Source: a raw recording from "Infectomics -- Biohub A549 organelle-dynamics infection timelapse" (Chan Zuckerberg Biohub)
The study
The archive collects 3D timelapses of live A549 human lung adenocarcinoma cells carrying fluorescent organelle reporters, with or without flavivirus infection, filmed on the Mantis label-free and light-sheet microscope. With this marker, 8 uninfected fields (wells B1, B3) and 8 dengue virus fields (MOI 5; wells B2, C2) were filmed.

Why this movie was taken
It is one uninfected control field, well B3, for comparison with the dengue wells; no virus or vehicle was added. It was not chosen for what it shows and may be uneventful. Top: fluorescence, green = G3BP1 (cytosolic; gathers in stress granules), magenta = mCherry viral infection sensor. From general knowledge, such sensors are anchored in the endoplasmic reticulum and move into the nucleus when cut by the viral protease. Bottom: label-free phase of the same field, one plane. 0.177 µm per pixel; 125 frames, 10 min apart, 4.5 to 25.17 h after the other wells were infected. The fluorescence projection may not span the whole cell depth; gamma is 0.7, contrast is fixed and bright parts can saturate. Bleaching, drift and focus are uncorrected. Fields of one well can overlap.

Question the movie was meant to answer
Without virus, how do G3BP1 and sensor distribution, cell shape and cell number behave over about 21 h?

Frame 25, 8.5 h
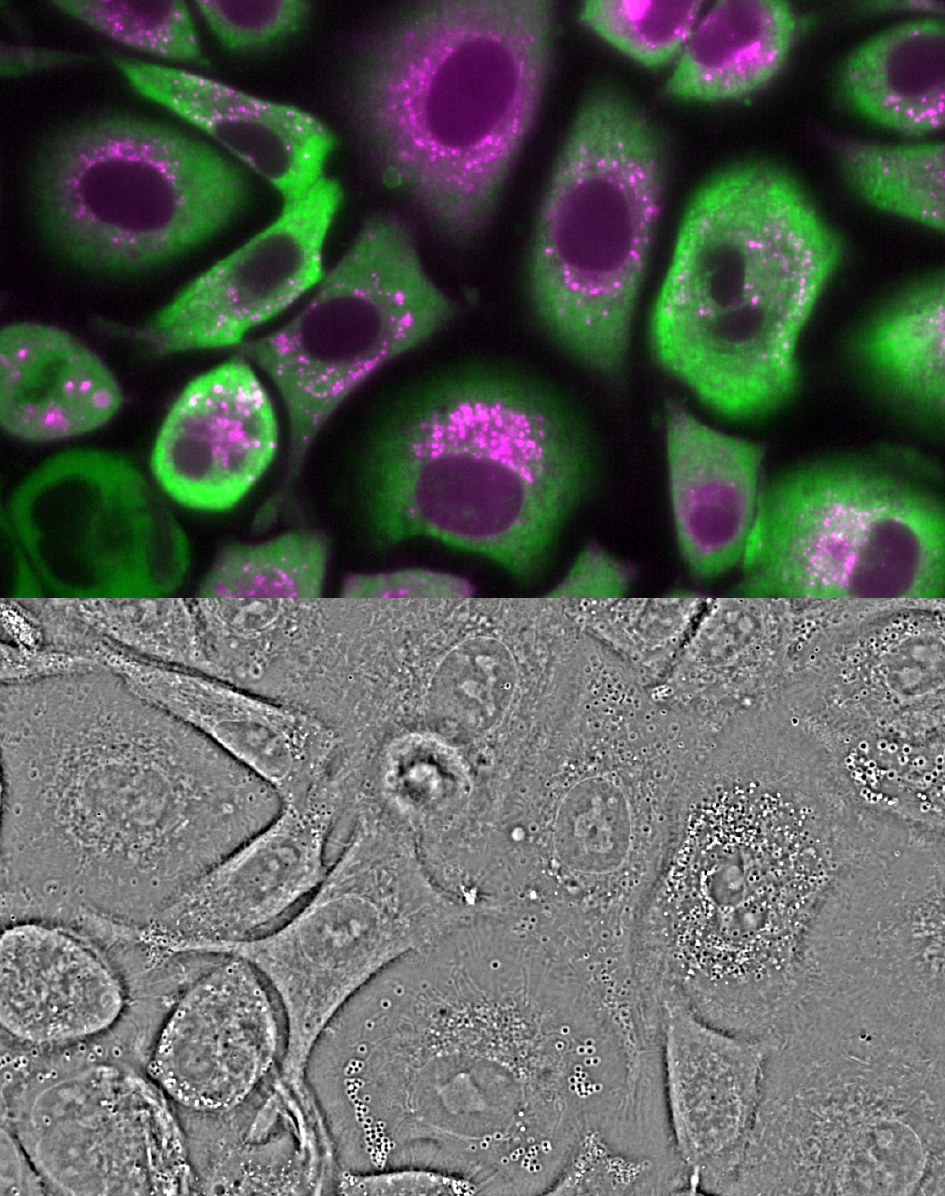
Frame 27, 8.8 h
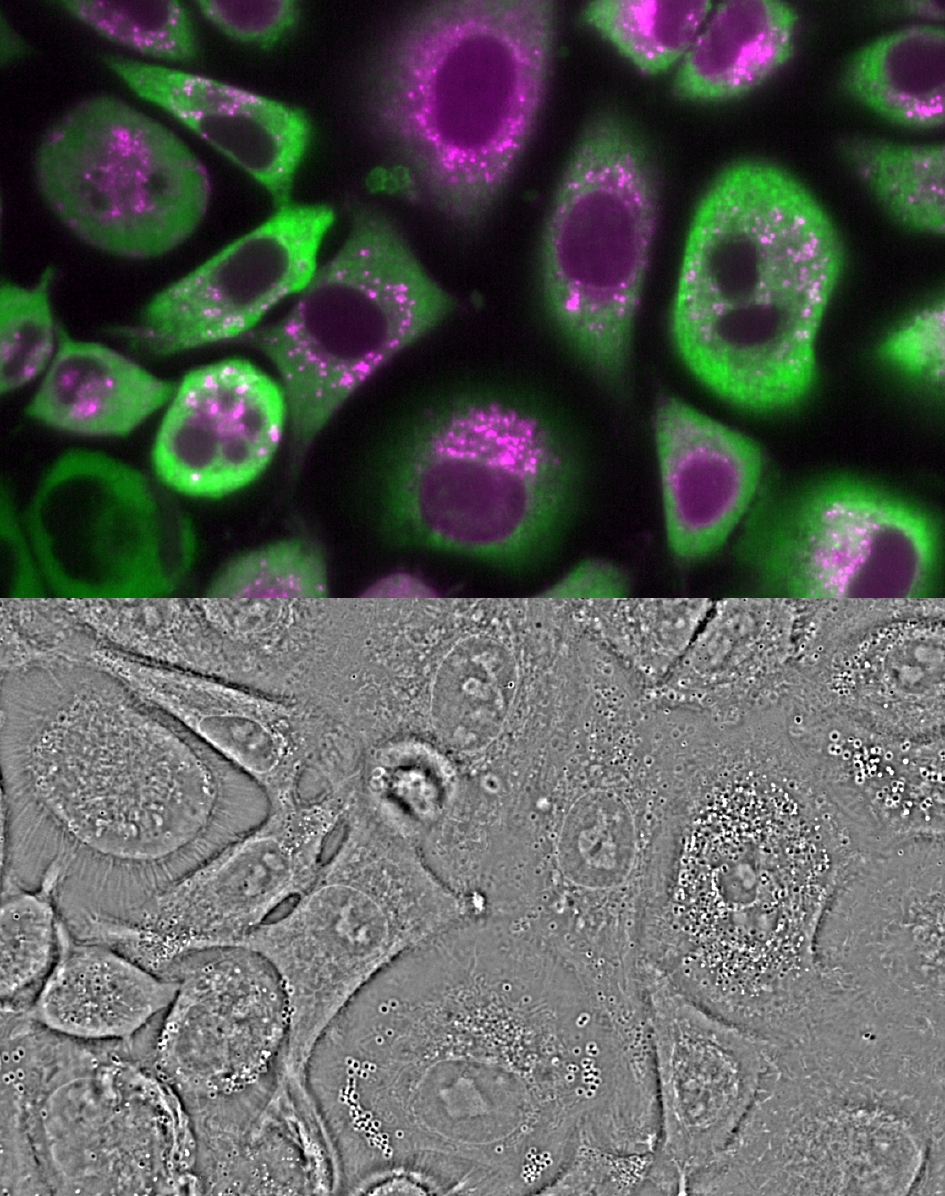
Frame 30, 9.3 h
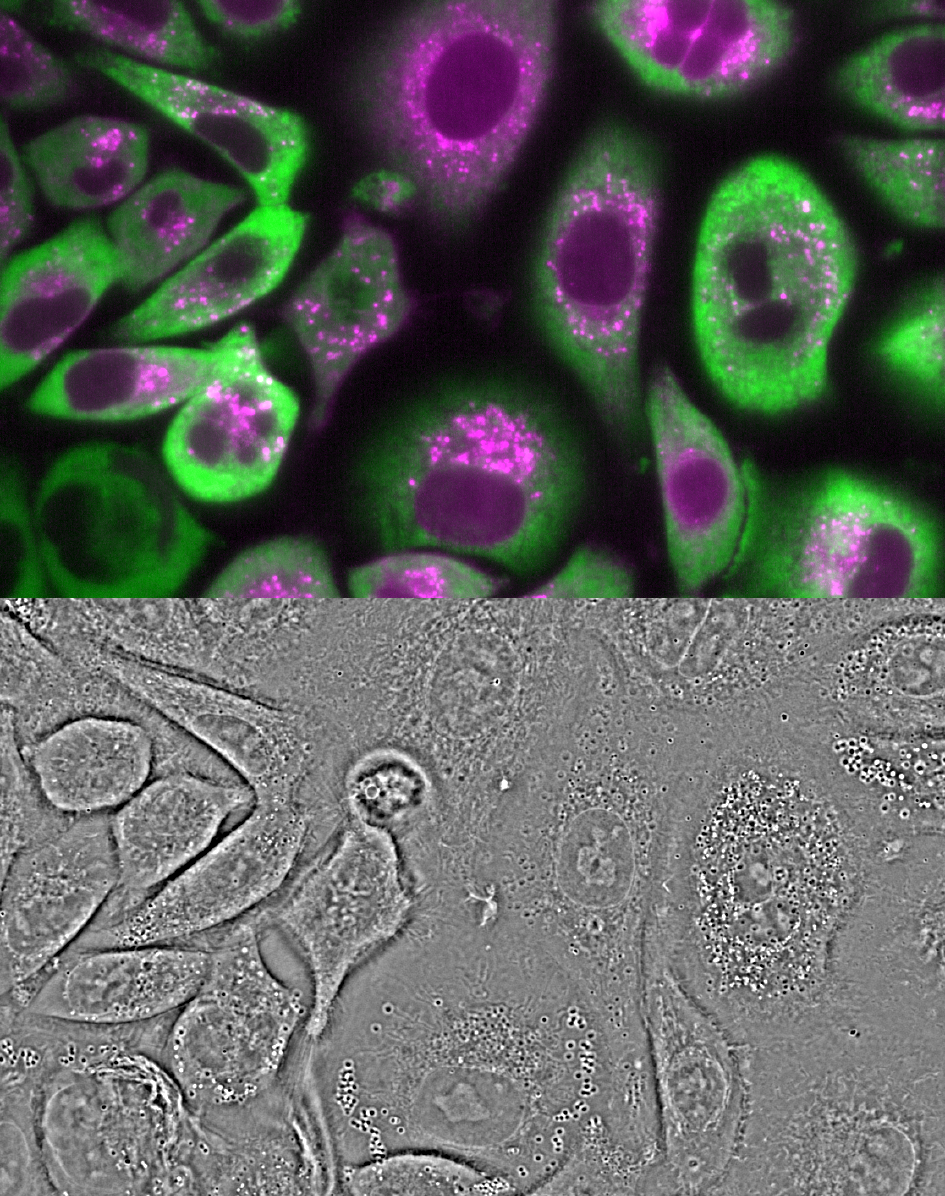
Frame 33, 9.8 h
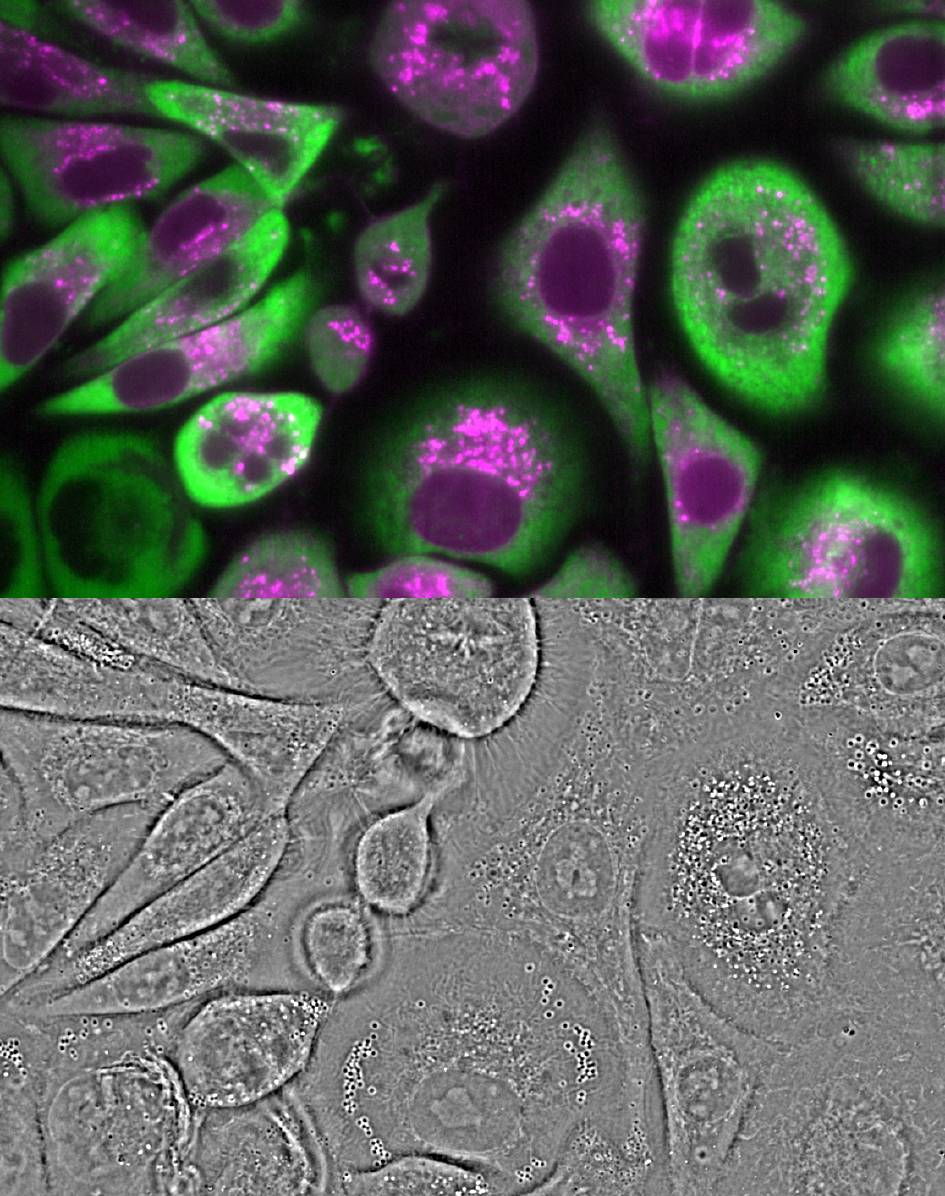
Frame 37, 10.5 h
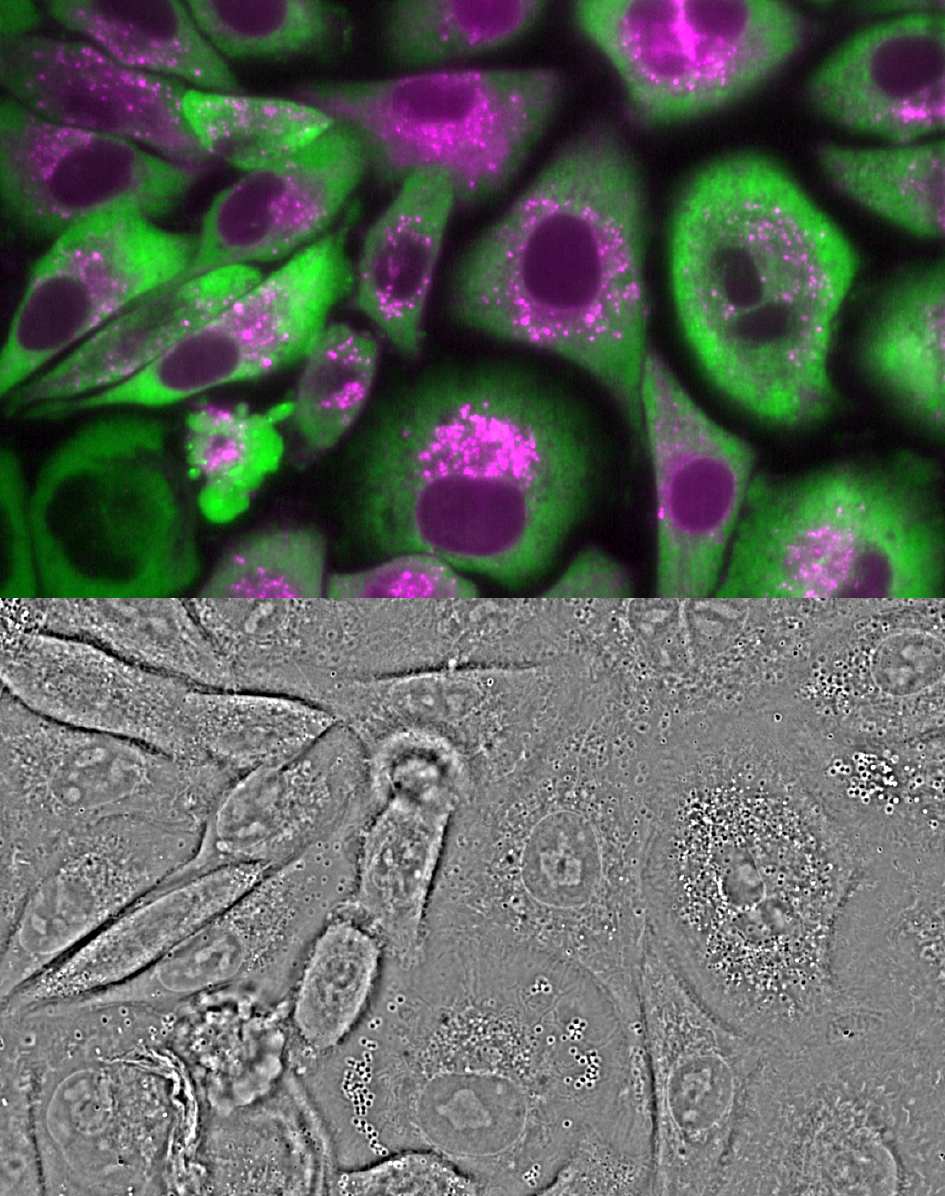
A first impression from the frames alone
Sisters seem to become one binucleate cell hours after separating, via a stage with an mCherry line between the nuclei. Seen: two daughters of the 7.7 h division are parted by a gap that closes by 9.3 h. At about 9.7-11.5 h a narrow bright mCherry line lies between the two nuclei; it then gives way to one shared cluster of puncta beneath them, and the nuclei stay together to the end. Inference: the line may be organelles or ER squeezed at a regressing furrow or at apposed membranes, and the single cluster suggests pooled microtubule organisation. This gives a staged route to binucleation without virus. Tight overlap of two separate cells remains possible.

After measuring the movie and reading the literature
Dividing cell reopens and keeps two nuclei
In an uninfected lung cancer culture, a cell that seemed to have split in two lost the gap between its halves about 1.5 hours later and stayed together with two nuclei, and one similar event was seen in each of two other uninfected movies.

What cannot be shown comes first: without membrane or midbody markers, photobleaching or the z-stack, cytoplasmic continuity and an unsevered bridge are inferred. What is seen is 1 event in this movie and 1 in each of 2 of 5 other movies opened (3 of 5 uninfected movies, 2 wells). Divisions were not counted, so there is no rate.

In well B3, a cell at the upper edge cleaves between frames 19 and 20 (7.7 h). Its two daughters lie beside each other with a dark gap in G3BP1 and a dark cleft in the label-free image. The weakest G3BP1 level along the best path between them is 0.18-0.29 of cytoplasm for four frames, then 0.41-0.57, 0.94 at frame 29 (9.2 h), 0.79 at frame 30, and 0.98-1.0 at sampled frames from 32 to the end. The phase cleft disappears at the same time. Afterwards there are two nuclei, one visible outline and, from about 12 h, one cluster of mCherry puncta; late on, the nuclei part and puncta fill the space between them. Tight overlap of two cells is unlikely.

The reader's 'line' needs correcting. A thin line appears when the nuclei touch and lasts for hours; it does not give way. A separate thick bar (10.0-11.3 h) resolves into puncta that gather below the nuclei. The thin line is most simply two nuclear envelopes side by side carrying the ER sensor, which is untested.

In B3_001000 a fully framed division shows a G3BP1 trough of 0.69-0.87 at frames 30-36, with no midway dip from frame 38. The nuclei then close from 23.6 to 12.2 um, a line 1.3-1.7 times nuclear level forms, and opposite puncta clusters merge only many hours later. That slowness speaks against a fixed sequence. In B1_000001, without sensor, a dark boundary vanishes about 2.3 h after cleavage by eye; my path measure showed no step there. Sisters and neighbours in B3_000000 keep their boundary for hours.

Late cytokinesis failure explains this best. The projection may hide a bridge and make the cell look more divided than it was; the single-plane phase argues that the later loss of the boundary is not a projection effect. Re-fusion after abscission is not excluded. Light exposure may contribute.

The nearest paper opened, PMC11090133, shows late furrow regression giving binucleate human hepatocytes. What remains new is the setting and the pooling of puncta in 2 events. The record reports nothing on it. The practical message is that binucleation occurs here without virus.

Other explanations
1. Two separate cells tightly overlapping or pressed together (about 5%). For: fluorescence is a projection; part of the pair is off-frame; no membrane marker. Against: phase (one plane) and G3BP1 boundaries both vanish; puncta pool; nuclei later part with puncta-filled cytoplasm between; touching sisters and neighbours in B3_000000 keep a visible boundary for hours (one sister pair and one neighbour pair viewed); two fully framed repeats.
2. True re-fusion of sisters after completed abscission (about 8%). For: a clear gap, and in B1_000001 a boundary lasting about 2 h. Against: 1.5-2.3 h is within the usual time before abscission (established knowledge), and regression needs no fusion machinery. The movies cannot show abscission, so this is not excluded.
3. Line as furrow or membrane remnant: possible at frames 29-33, where a brighter dot sits on the line (bridge remnant or punctum, untested). The long-lived line fits nuclear envelopes better.
4. Imaging artefact (about 2%). The projection may not span the cell, so it can hide a bridge and exaggerate the gap; that would make the early 'separation' incomplete, which is what cytokinesis failure predicts. Projection overlap could hide a boundary later, but the single-plane phase agrees. The frames are consecutive, not averaged, and neighbours in the same frames do not change. Gamma 0.7 and saturation affect ratios, not the presence or loss of the gap.
CAUSE: intrinsic A549 instability, light exposure and reporter expression cannot be separated. One of 3 cases lacks the sensor, so the sensor is not required.

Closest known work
NEAREST, OPENED: PMC11090133 (passages read): live imaging of human hepatocyte organoids. Cells initiate cytokinesis with normal timing and form, then regress the furrow late and become binucleate through lost midbody anchorage; 5-8% of M phases. Same: late regression after an apparently normal furrow. Differs: hepatocyte endomitosis, tubulin/E-cadherin markers, no organelle pooling in the passages read. What is left as new here: only the setting (untreated A549) and the view of two puncta clusters becoming one (2 events).
PMC4891019 (abstract opening only): cytokinesis regression as the main cause of multinucleated cells in normal and cancer-derived human lines. Differs: chrysotile treated.
PMC4910772 (abstract opening only): live imaging of binucleation in nanotube-exposed cancer cells. Differs: treated, other line.
PMC5438690 (opened with a word search, no match; abstract opening): more binucleate cells in tumour spheroids.
PMC10941482 (abstract opening only): blocked Golgi unlinking leads to binucleation; the reverse causal direction.
No paper found that films puncta of two sisters merging after regression, but the search was short and matches only titles and abstracts.

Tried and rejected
Against or unhelpful to the reading: the path bottleneck in B1_000001 showed no step (0.48-0.84 at frames 49-66, 0.63-0.70 at frames 72-80, 1.0 at frame 110), because the bright cells already touch and seeds were fixed by hand; that case rests on images.
In the main movie the bottleneck fell back to 0.79 at frame 30 after 0.94 at frame 29. Straight-line gap profiles gave 0.83 at frame 29 but 0.48 and 0.16 at frames 30 and 32; those lines crossed the G3BP1-poor nuclei, so they were replaced. In B3_001000 the a check ratios after frame 36 were meaningless (up to 1.38) for the same reason, and a check still finds dips of 0.23-0.29 at frames 38-39, off-centre.
The main-movie line is faint at frames 30-31 (about 1.2x nuclear level).
The puncta of B3_001000 did not pool at the same speed as the main case, which speaks against a fixed staged route.
Template matching for overlapping fields scored only 0.06-0.12, so the off-frame half was not recovered.
No division count or failure rate was made; no frequency is claimed.

